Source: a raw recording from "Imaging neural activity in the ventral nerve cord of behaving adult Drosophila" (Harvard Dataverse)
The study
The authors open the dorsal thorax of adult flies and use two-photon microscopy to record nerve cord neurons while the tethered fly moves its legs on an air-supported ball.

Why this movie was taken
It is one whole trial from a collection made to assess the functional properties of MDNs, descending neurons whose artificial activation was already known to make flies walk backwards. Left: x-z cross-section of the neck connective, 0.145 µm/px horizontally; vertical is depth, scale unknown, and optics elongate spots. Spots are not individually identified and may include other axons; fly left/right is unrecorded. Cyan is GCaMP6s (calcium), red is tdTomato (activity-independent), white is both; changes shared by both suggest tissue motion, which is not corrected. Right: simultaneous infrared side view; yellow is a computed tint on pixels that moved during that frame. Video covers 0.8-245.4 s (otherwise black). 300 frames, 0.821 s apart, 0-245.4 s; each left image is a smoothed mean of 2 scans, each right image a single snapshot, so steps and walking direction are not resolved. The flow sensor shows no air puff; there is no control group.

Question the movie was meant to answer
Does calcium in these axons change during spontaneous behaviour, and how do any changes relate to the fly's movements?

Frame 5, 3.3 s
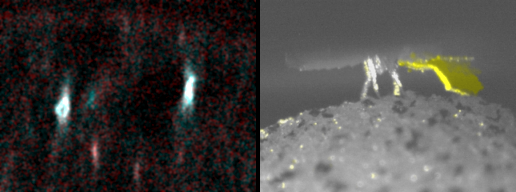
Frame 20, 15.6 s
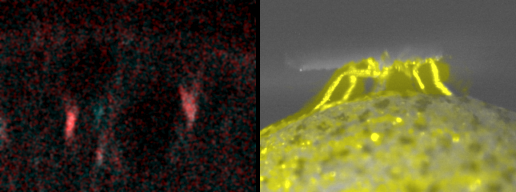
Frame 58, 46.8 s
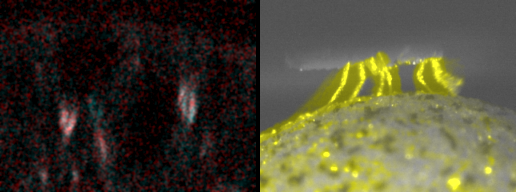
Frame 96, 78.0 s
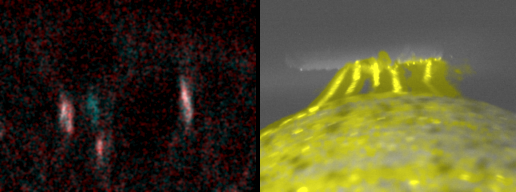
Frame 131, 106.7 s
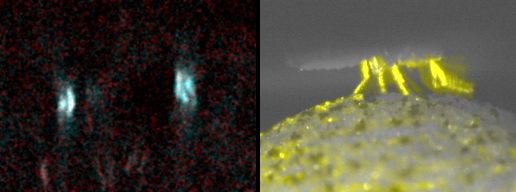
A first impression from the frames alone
Two kinds of stop: calcium rises when all visible legs are planted, and falls or is past its peak when one leg sweeps in the air. Seen: at 90.3-91.1 s and 197.0 s the ball is nearly still with no obvious sweeping leg, and GCaMP6s rises against tdTomato in both axons. At about 3.3, 10.7-14.0, 107.5 and 146.9 s a leg at one end sweeps in the air and GCaMP6s is falling or already low; at 228.2 s it is still high but has slipped by 229.0 s. The restarts differ too: after 91.1 and 197.0 s they begin with raised calcium, after 14.0 and 147.7 s with very low calcium. This split could explain why stops looked inconsistent in the notes. Inference: a whole-body halt, or preparation to reverse, may recruit the axons, while a stop for grooming-like movement may not. There are only seven stops, the split was made after seeing the data, GCaMP6s lags spiking, and a raised leg on the far side could be hidden.

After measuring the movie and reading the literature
Backward-walking neurons separate quiet stops from foreleg-sweep stops
In four recordings from two flies, calcium in neurons linked to backward walking rose across 7 of 8 stops with the legs planted and fell across 37 of 45 stops with sweeping forelegs, though the planted-stop rise is not secure in the second fly and may simply precede walking backwards.

What could not be tested comes first. Walking direction is not in these files, so I cannot say whether planted stops are merely the threshold of a reversal; nor was full-rate, blind leg scoring possible. Planted stops do not differ significantly from matched stretches of movement (p=0.20), and in fly 3 alone the contrast is not significant (p=0.16).

Moonwalker descending neurons make flies walk backwards when activated. The first reader proposed that calcium rises at stops with all legs planted and falls when a leg sweeps. In the main movie this is so: 2 of 2 planted stops rise and 5 of 5 sweep stops fall. The two axons agree and red barely changes. The further claim that restarts differ fails.

Fly 3 shows the abdomen at image left, so the sweeping limb is a foreleg. That it grooms is inferred.

Over four trials of two flies, scored by movement tint alone, 7 of 8 planted stops rise and 37 of 45 foreleg stops fall (p=0.0004). The difference survives correction for starting calcium, frame offsets and altered thresholds, and removal of the discovery movie together with the stop beside an air puff (4/5 rising, p=0.028). A red-only mask without clipped pixels gives the same result in each spot. Scan averaging blurs timing by about a frame but could not produce opposite signs.

The fall is the firmer half. Foreleg stops drop more than level- and duration-matched movement in 33 of 45 cases (p=0.0001), although only 3 of 5 in the main movie. Fitted decay is mostly 3-4 s, so absence of drive is enough; inhibition need not be assumed.

The rise is weaker. Among five planted stops lasting two or more frames, the ratio climbs within the planted frames in three and drops in two. In 7 of 8 it is higher in the first frame after the stop, as a prelude to movement would give. One halt in fly 3 favours more: 0.37 while the forelegs sweep, then 0.91-1.01 once they are down, ball still. It is a single case.

The paper already reports MDN activity before brief backward walking, which may account for the planted rise. In the passages read it does not treat stops or grooming in MDNs. The nearest idea elsewhere is BRK neurons, recruited only in some halts. What remains as new is low MDN calcium drive during foreleg sweeping, in two flies. The archived ball velocities could decide the rest: do planted stops without a following reversal still show the rise?

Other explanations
1. Decay from a higher starting level (about 30% as the whole account of the fall; certainly contributes). For: foreleg stops start at median 0.86; above 1.0, 72% of moving windows fall too, against 18/20 foreleg stops. Against: matched comparison p=0.0001 overall, though only 3/5 in the main movie; frame-level residuals p=0.036, <0.001, <0.001 but p=0.41 in other3.
2. Known pre-backward activity, caught at zero speed (about 55% as the cause of the planted rise; this overlaps the best explanation). For: the paper's result; calcium higher after legs resume in 7/8; planted no different from matched movement (p=0.20). Against: a rise within planted frames in 3/5 multi-frame stops and in the single mixed halt. Direction of the next walk is untested.
3. Ball pushing (about 15%): known for dMANs. Not excluded, but the paper describes pushes as rotating the ball, and the ball was still.
4. Tissue motion, focus, clipping or averaging (about 5%): red-only mask with clipped pixels removed gives 6/7 and 7/8 planted rising, 37/44 and 33/42 foreleg falling in the two spots. In other movies red also rose slightly at planted stops (dlogR +0.16 to +0.24 against dlogG +0.41 to +0.94), so motion contributes a little.
5. Post-hoc split and small numbers (about 10%): tint scoring was automatic, but I set thresholds after seeing the movies; only two flies.
6. Air puff: fly 3 16:17 frame 25 lies 1-2 frames before the 24.9 s puff; without it 6/7 rise, p=0.0016.

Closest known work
Nearest: PMC6197219 (opened, passages): MDN activity before backward walking, same data collection. Left as new: the difference between planted and foreleg-sweep stops, above all the fall during sweeping; the planted rise may be the paper's own result.
PMC11446846 (opened, passages): BRK neurons are recruited only in a subset of halts, ball pushing or grooming, and BRK activation blocks MDN-driven backward walking. Same idea of distinct halts, different cells; in the passages read, no spontaneous MDN recording.
PMC9605690 (opened, passages): descending populations encode walking, head grooming, rarely resting; backward walking too rare to analyse.
PMC10076225 (opened, passages): ascending neurons encode rest, pushing, grooming; MANs encode pushing and backward walking. Different cells.
PMC7710706 (opened, passages): MDN targets by optogenetic activation; no MDN recording in behaviour found.
PMC13001486 (opened, passages): MDN clustering and synchrony; no grooming contrast found.
PMC6395010 (abstract in search only): brain-wide activity rises with walking, not grooming.

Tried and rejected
Restart difference: rejected. First hind-leg threshold of 0.06 mislabelled fly 3 foreleg frames because the tint box includes the ball edge; before that fix the frame-level planted-minus-sweep difference was absent in other2 (p=0.47, one planted frame). Threshold raised to 0.25 for fly 3 and bouts rescored. Posture as a proxy for walking direction: rank correlations -0.23, -0.25, 0.07, -0.08, not usable. Hind-leg halts in fly 3 16:28 (four bouts) had slopes of -0.10 to +0.02; too few to class. Rises of 0.25 or more over two frames are common while moving in the main movie, so they are not special to stops. Frame offsets of -1 and +1 keep the group difference; foreleg falls become 34/45 and 39/45, planted rises 7/8 and 6/8. Averaging of 2 scans and 0.82-0.97 s frames blurs timing by about a frame and cannot settle order within one-frame stops (3 of 8 planted), but does not know the leg state, so it could not create opposite signs.

